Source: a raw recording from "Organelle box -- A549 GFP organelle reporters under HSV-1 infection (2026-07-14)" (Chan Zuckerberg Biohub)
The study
Live A549 human lung adenocarcinoma cells, each well carrying one GFP-tagged organelle marker, were left uninfected or infected with mCherry-tagged herpes simplex virus 1 (HSV-1) at MOI 3 and filmed on a spinning-disk confocal. The collection surveys several organelle reporters during infection.

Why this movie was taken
It is one of 32 infected fields for this marker (wells C2, D2; this one is C2), with 18 uninfected fields for comparison. It was not selected for what it shows. Four panels of one field: top left, GFP labelled EDC4 (P-bodies), but the name is doubtful, as the pattern matches ATG101 (autophagosome formation sites) on other plates and lines may have been swapped; top right, label-free phase, one plane; bottom left, viral mCherry, which fills infected cells, one plane; bottom right, Hoechst (DNA), one plane. GFP is a maximum projection that may not span the cells' whole depth. Seven frames, at 0, 3, 6, 9, 12, 15 and 18 h after virus addition; 0.351 µm per pixel. Cells can move, divide or detach unseen between frames. Contrast is fixed, gamma 0.7, and the brightest parts can saturate. Bleaching, drift and focus are uncorrected.

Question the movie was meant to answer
Do the GFP pattern, cell shape, nuclear DNA and viral mCherry signal change over 18 h after HSV-1 is added, and if so when and in which cells?

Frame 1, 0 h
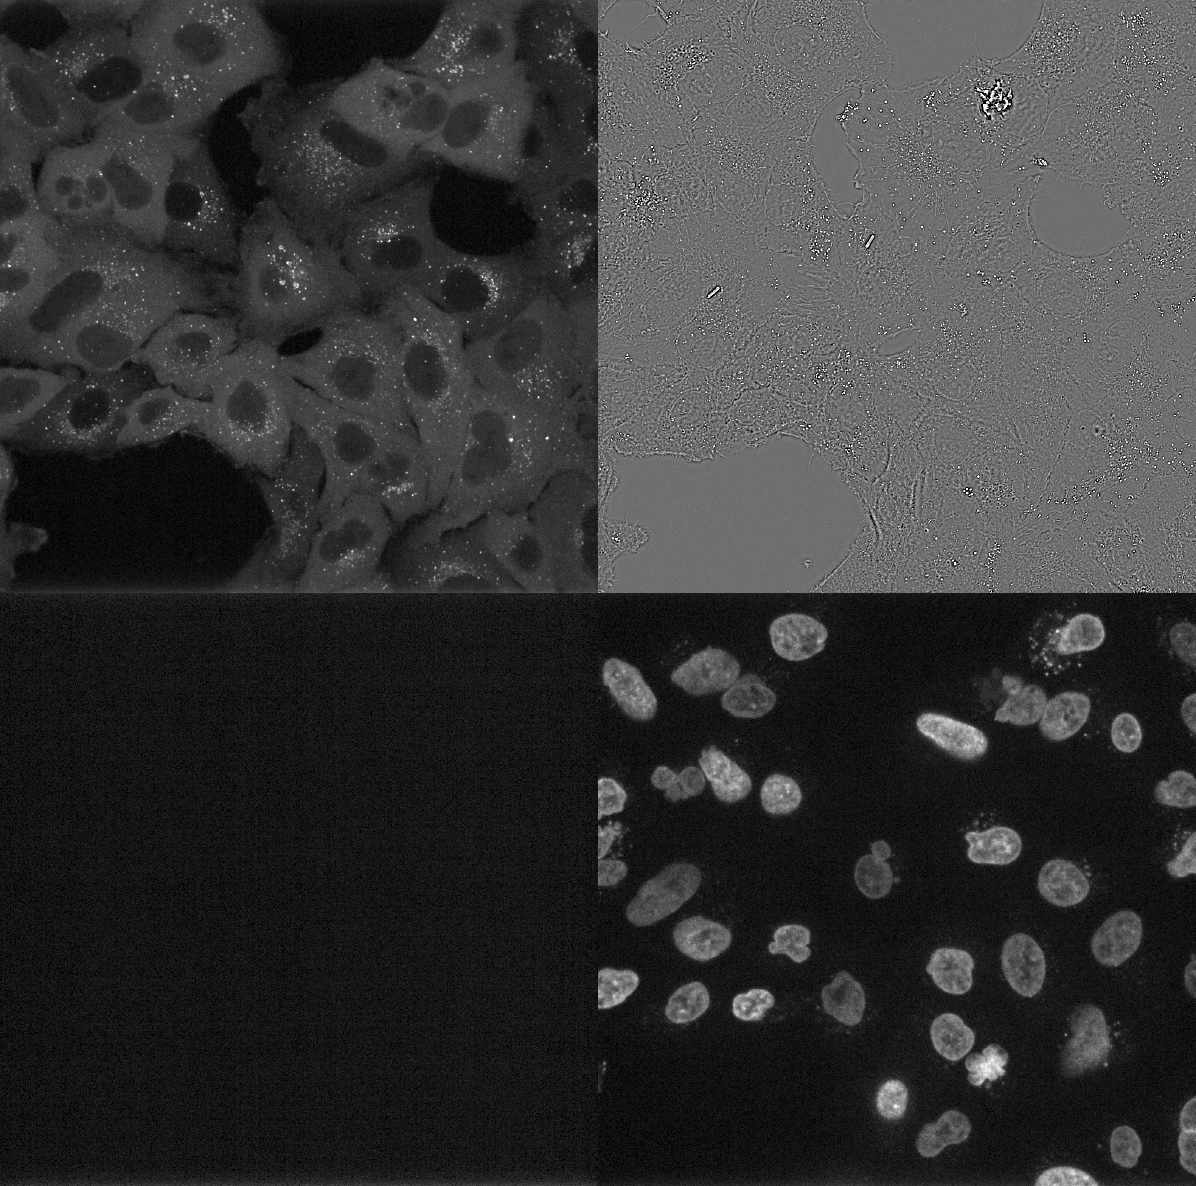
These A549 lung carcinoma cells are still in their pre-expression state: they lie flat in a patchy sheet with cell-free gaps, and viral mCherry is at background. That fits time zero, since HSV-1 must enter, carry its capsid to a nuclear pore and release its genome before viral genes are expressed; it does not tell us which cells have taken up virus.

The GFP-tagged protein sits mostly diffuse in the cytosol and is largely kept out of the nuclei, with a minority gathered into small puncta, scattered in some cells and clustered beside the nucleus in others. If it is EDC4, the puncta are P-bodies, where mRNA is decapped and stored; if ATG101, they are sites where the ULK1 complex starts autophagosomes. The pattern alone cannot decide. HSV-1 is known to attack both pathways, degrading mRNA through vhs and restraining autophagy through ICP34.5.

Most nuclei are oval with textured chromatin, but several are lobed or split into clustered micronuclei, probably from earlier faulty divisions in this aneuploid line. These irregularities predate any viral effect, so they are the baseline. Known later signs of infection include replication compartments displacing host chromatin, and cell rounding.

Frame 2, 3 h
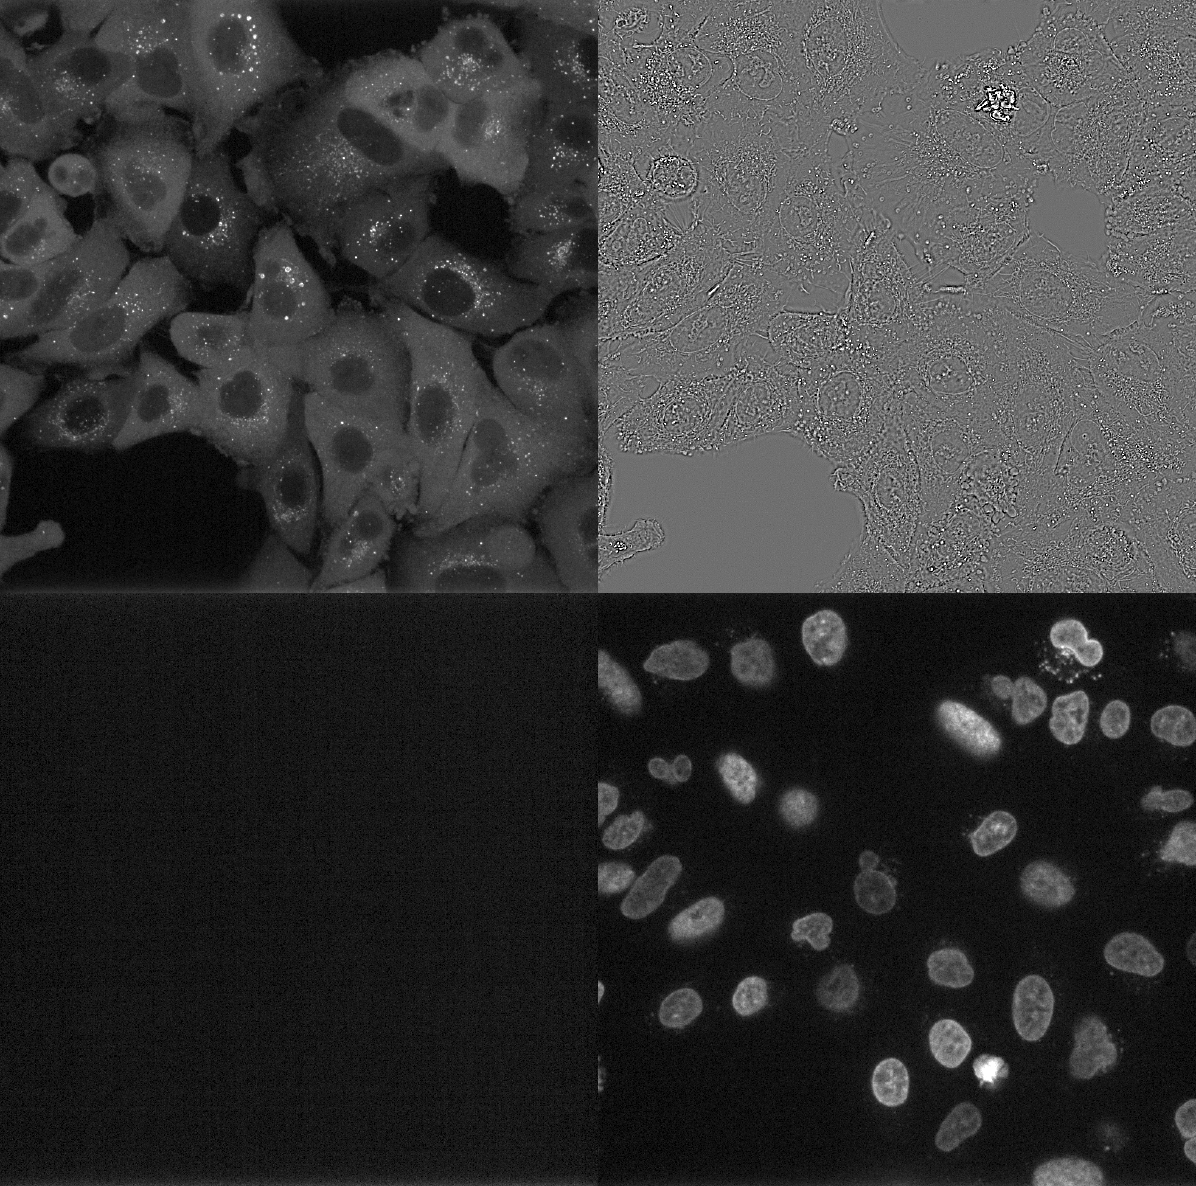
Infection is still silent by the reporter at 3 h: viral mCherry stays at background in every cell. This is compatible with genomes having reached some nuclei and immediate-early genes being switched on, because a late or slowly maturing reporter would lag behind. Nuclei show no clear replication compartments or chromatin pushed to the rim; the softer chromatin in some is probably a focus effect.

The sheet remains motile, and its cells shift and partly close two of the smaller gaps. The two clearest changes are in cells that were abnormal at the start. The one with clustered micronuclei has shrunk from flat to a small sphere without condensing its DNA, which argues against mitosis. Another's lobed nucleus has compacted and brightened, probably as it dies. Neither can be assigned to virus.

The GFP-tagged protein keeps its diffuse pool and puncta. One cell near the top now has larger, brighter puncta alongside its nucleus, but no field-wide shift accompanies this.

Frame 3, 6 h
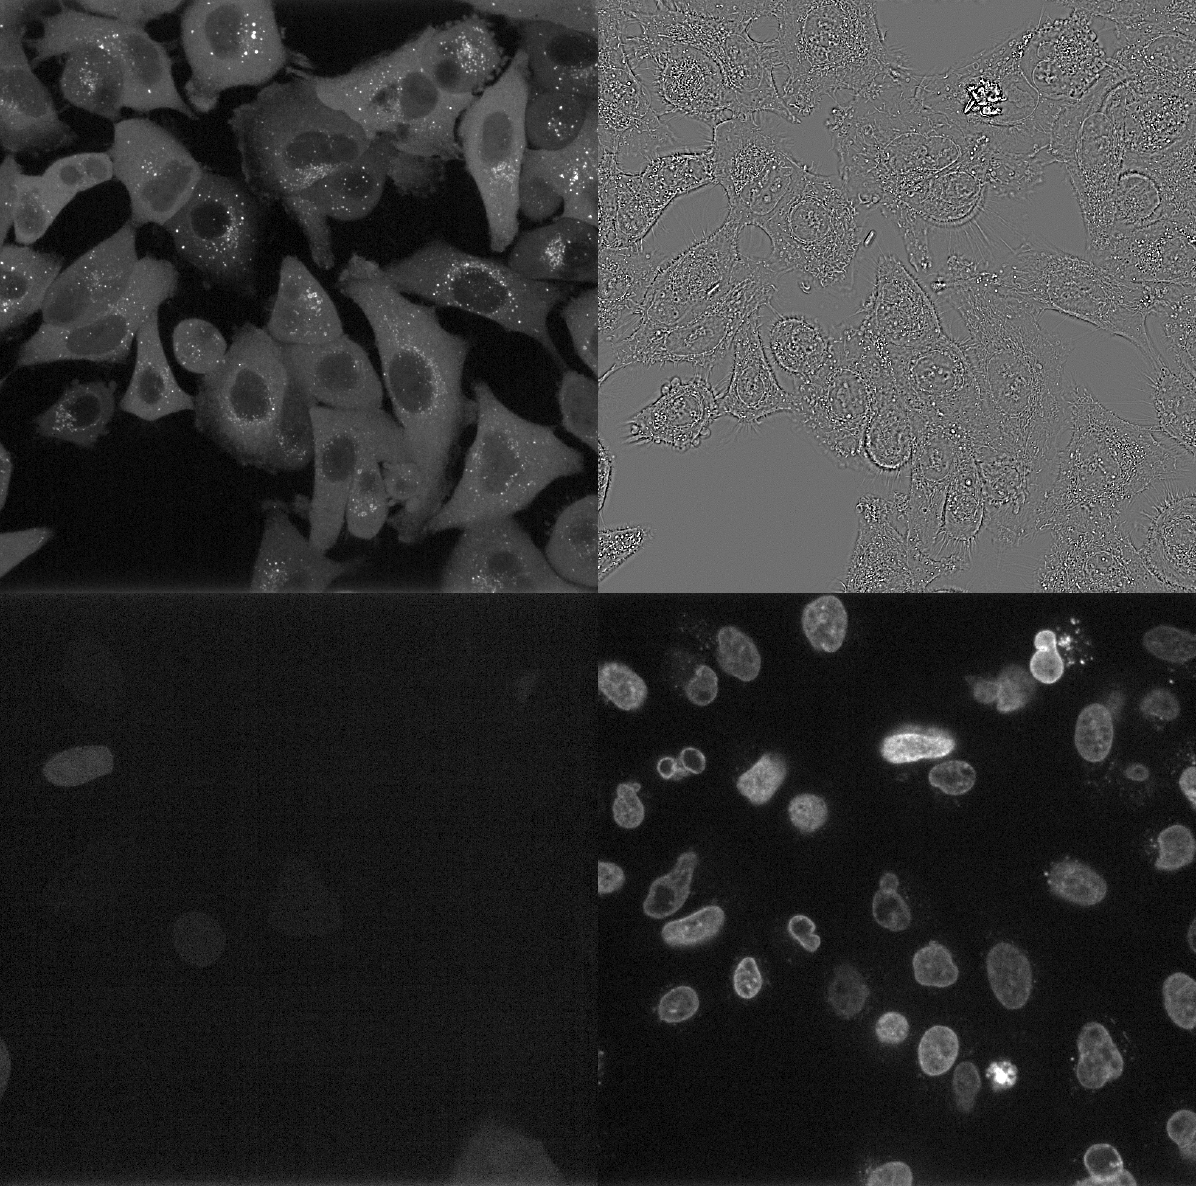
Viral gene expression has now become detectable: at 6 h a few cells have accumulated mCherry, while most remain at background. The strongest is the cell with clustered micronuclei, which has elongated again after its earlier rounding. That rounding may therefore have been an early infection response, although its timing cannot prove this.

Nuclear DNA changes in the same cells. The micronuclei now have hollow, bright-rimmed chromatin, as does the nucleus of a lobed-nucleus cell that has rounded while turning mCherry-positive, and that of a cell at the lower edge that is almost as bright as the micronucleated one. This fits viral replication compartments pushing host chromatin to the nuclear periphery, though a single plane can exaggerate a rim. The uneven onset probably reflects different genome doses and times of nuclear entry; in Vero cells at MOI 5, onset of a viral mCherry also varied by more than 3 h (PMC5671993).

Cells across the sheet have also retracted, mCherry-negative ones included, and cell cover has fallen from about 80% to 66% of the field. Cover rises over the same hours in two uninfected fields, so the contraction is probably an early effect of infection that precedes detectable reporter in many cells. The GFP-tagged protein still forms puncta, with no consistent change marking positive cells.

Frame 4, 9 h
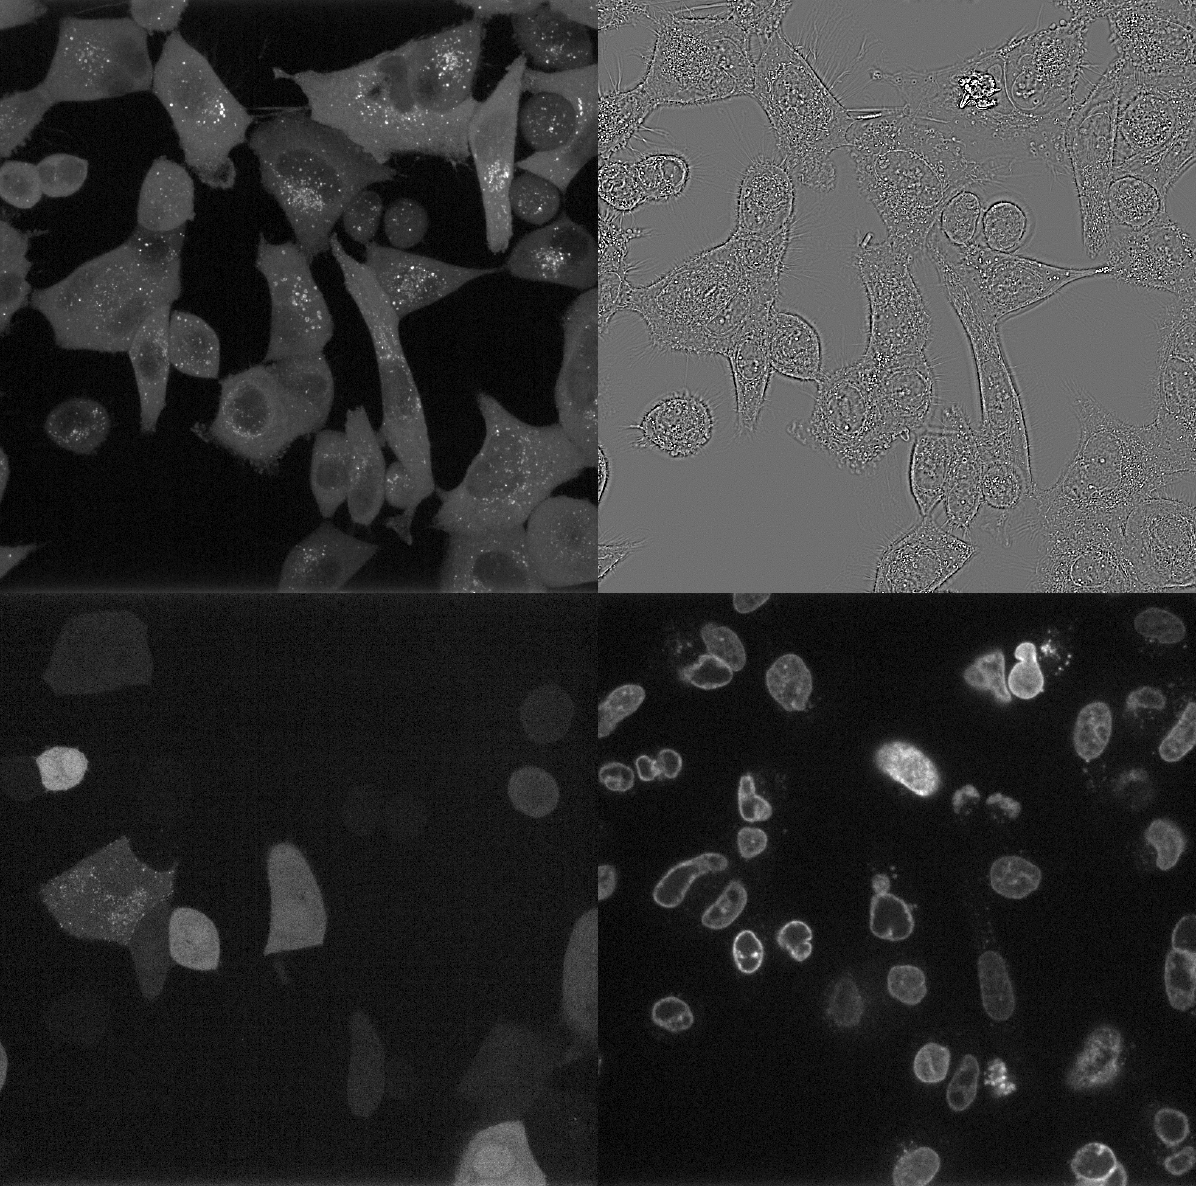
HSV-1 is moving into widespread viral gene expression, still out of step between cells. The micronucleated and lobed-nucleus cells have gained much more mCherry, and others, including the central cell with the blebbed nucleus, have brightened from near background; many remain faint or negative.

Nuclear remodelling is spreading with it. The central cell's chromatin now forms a thin rim around a hollow interior, as expected when replication compartments expand. Similar rims appear in some faint cells, including the isolated rounded one at left, so chromatin displacement can precede strong reporter accumulation.

Two neighbouring cells beside the central-left gap appear to have fused. At 6 h a clear boundary separated them and only the upper one was faintly mCherry-positive; now one outline encloses both nuclei, with continuous mCherry and GFP across it. The mCherry includes puncta, perhaps vesicles or viral assemblies. HSV-1 glycoproteins are known to drive such fusion. Near the centre, two small round cells with patchy DNA are probably daughters of an unseen division, since they stand where one rounded cell with one nucleus lay at 6 h.

Many cells have narrowed or retracted further, and cell cover is down to about half the field. GFP puncta are coarser in the central positive cell but sparse in the micronucleated one, so infection has no uniform effect on them yet.

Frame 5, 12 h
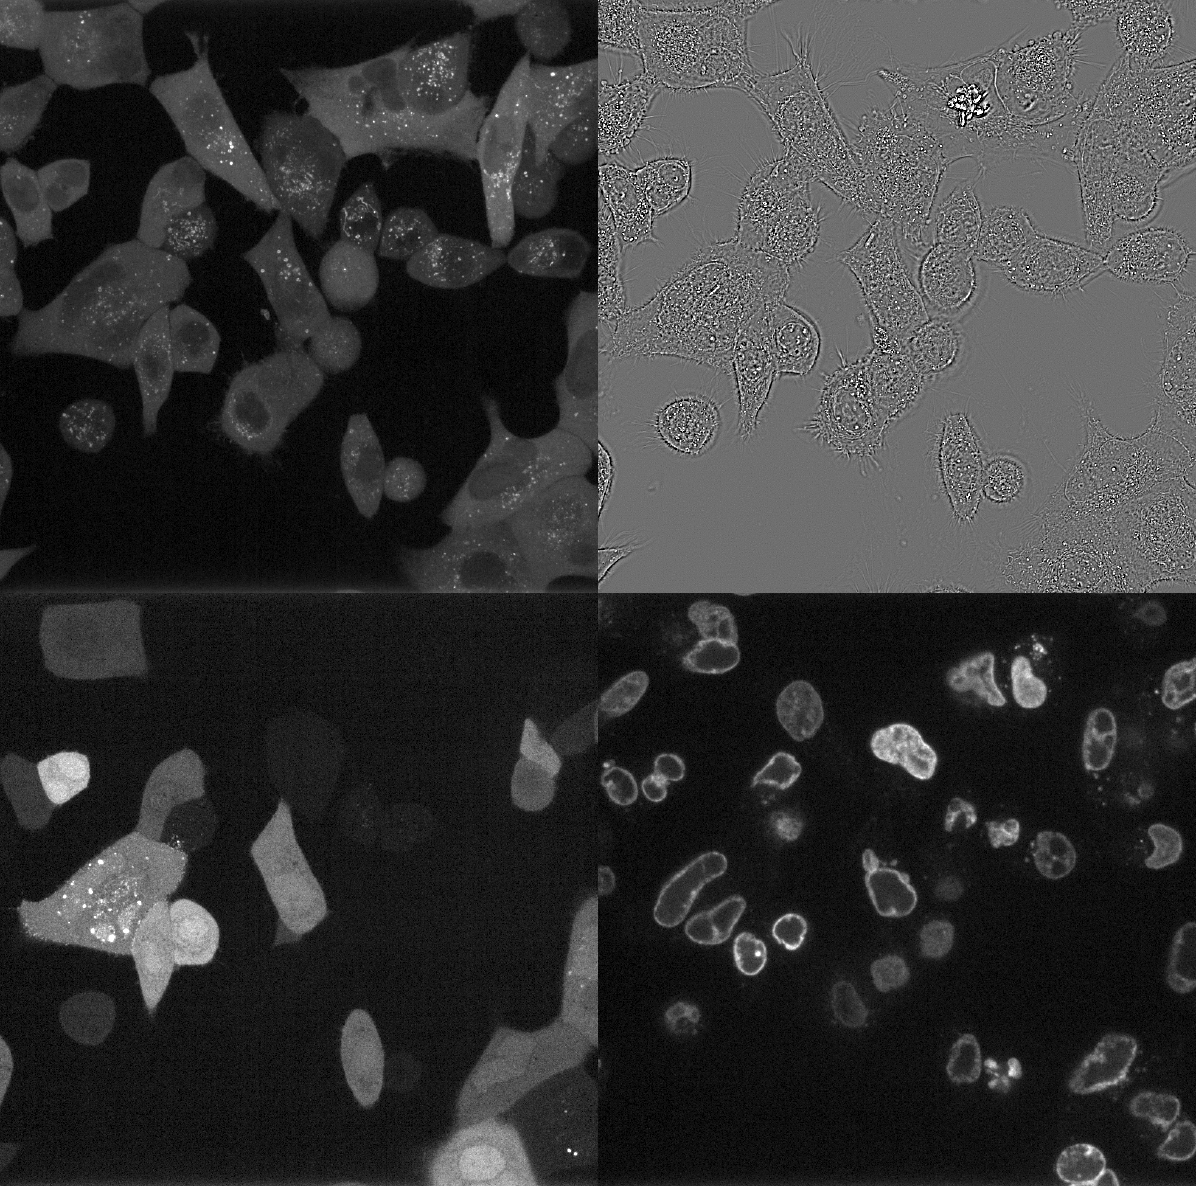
HSV-1 gene expression is accelerating and recruiting cells that were still near background at 9 h. The narrow cell beside the binucleate one has brightened sharply, the isolated rounded cell is now clearly mCherry-positive, and neighbours above have switched on. Sharp mCherry steps between touching cells show that fusion has not spread beyond the one binucleate cell.

That cell has gained diffuse mCherry, now nearly twice as strong over its nuclei as in its cytoplasm, while its puncta have grown into large bodies, perhaps lysosomes holding acid-resistant mCherry or viral protein aggregates. A weakly positive lower-right cell has a few such bodies too, so they do not require strong expression. The lobed-nucleus cell and the lower-edge cell also have stronger mCherry over the nucleus.

Chromatin rims are spreading. The bright upper-central nucleus has become mottled while its cell is barely positive, and a spindle-shaped cell at upper right has a hollow, partitioned nucleus with mCherry at or barely above background, again suggesting that remodelling can precede reporter accumulation. The probable daughters are now faintly positive with clumped DNA.

The GFP-tagged protein now forms coarse, partly strand-like structures in several rounded, weakly positive cells, but not in the strongest expressors, so this may be stage-dependent. The long central cell has probably rounded up: two smooth spheres, still mCherry-negative, now lie in this region, one of them where its upper end had been.

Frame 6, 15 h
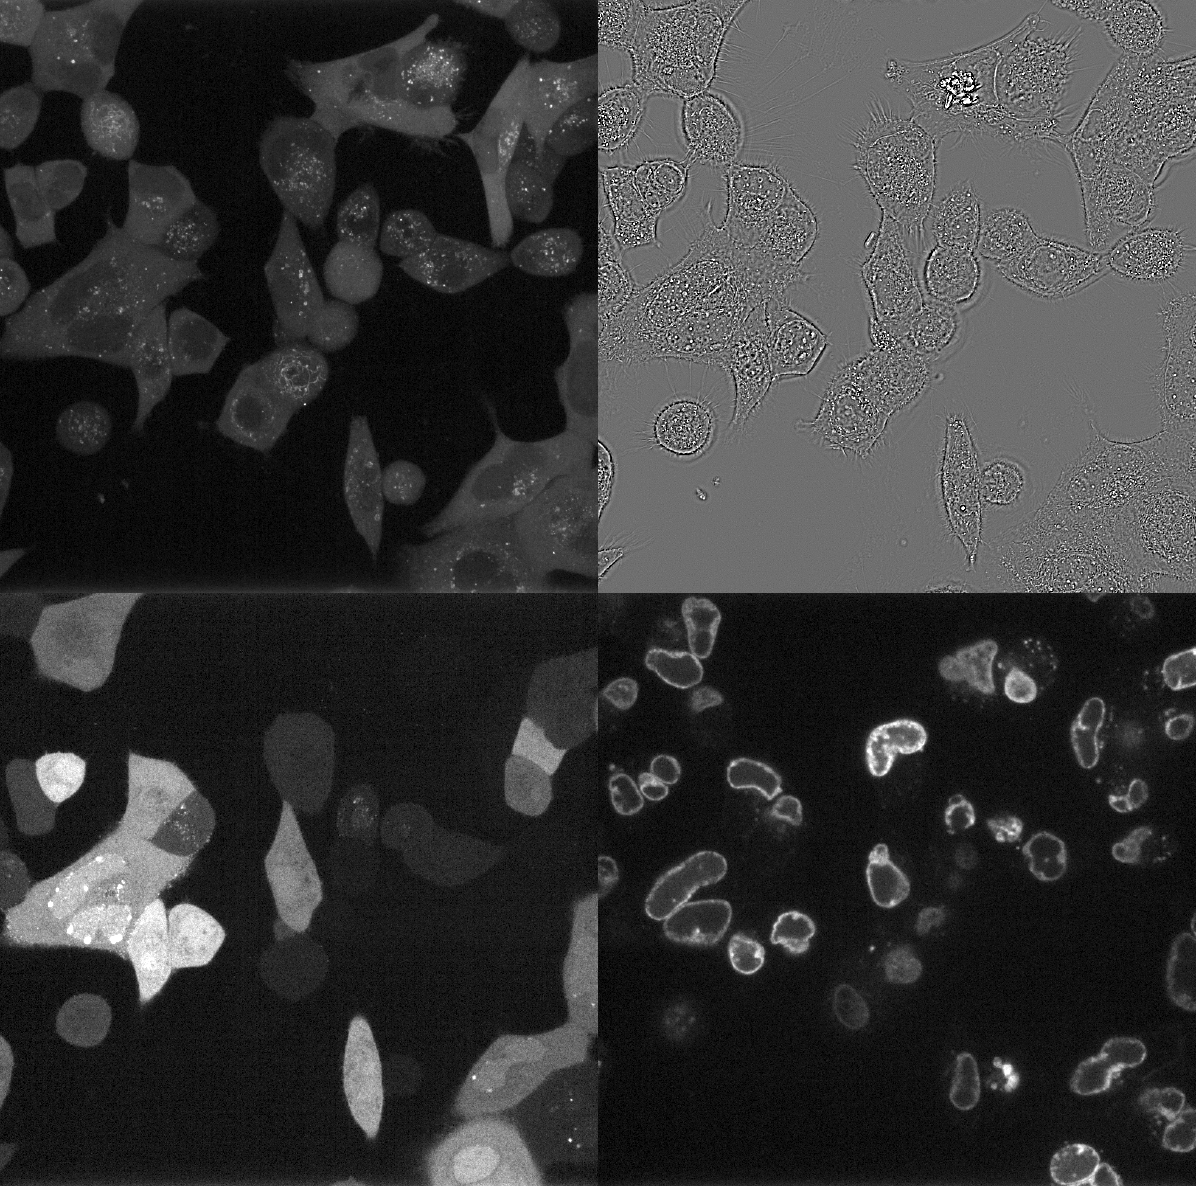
HSV-1 gene expression is still spreading and deepening. mCherry rises in most positive cells and appears in the rounded lower-central cell and a faint group right of centre. Below the upper edge, the pair with the bright phase cluster is still at background in one cell and barely above it in the other.

In the binucleate cell, mCherry remains concentrated over both hollow nuclei, about 1.5 times the cytoplasmic level, and its large bodies now line their edges. This weakens my lysosome suggestion; nuclear or perinuclear viral protein assemblies seem likelier, though one plane cannot place them. Its upper neighbour now matches it in mCherry, but a step in GFP still separates them, arguing against fusion.

The bright upper-central nucleus has gone from mottled to hollow and thick-rimmed while its cell's mCherry remains weak, strengthening the case that chromatin displacement comes first. One of the probable daughters now has a similar rim and mCherry puncta, so a cell that had apparently just divided is supporting infection.

Coarse GFP structures emerge around the nucleus of the newly positive rounded cell. In the isolated rounded cell, the cell below the binucleate one's upper neighbour and one probable daughter, the coarse structures of 12 h have broken into smaller puncta as mCherry rose. This fits a transient early-stage response.

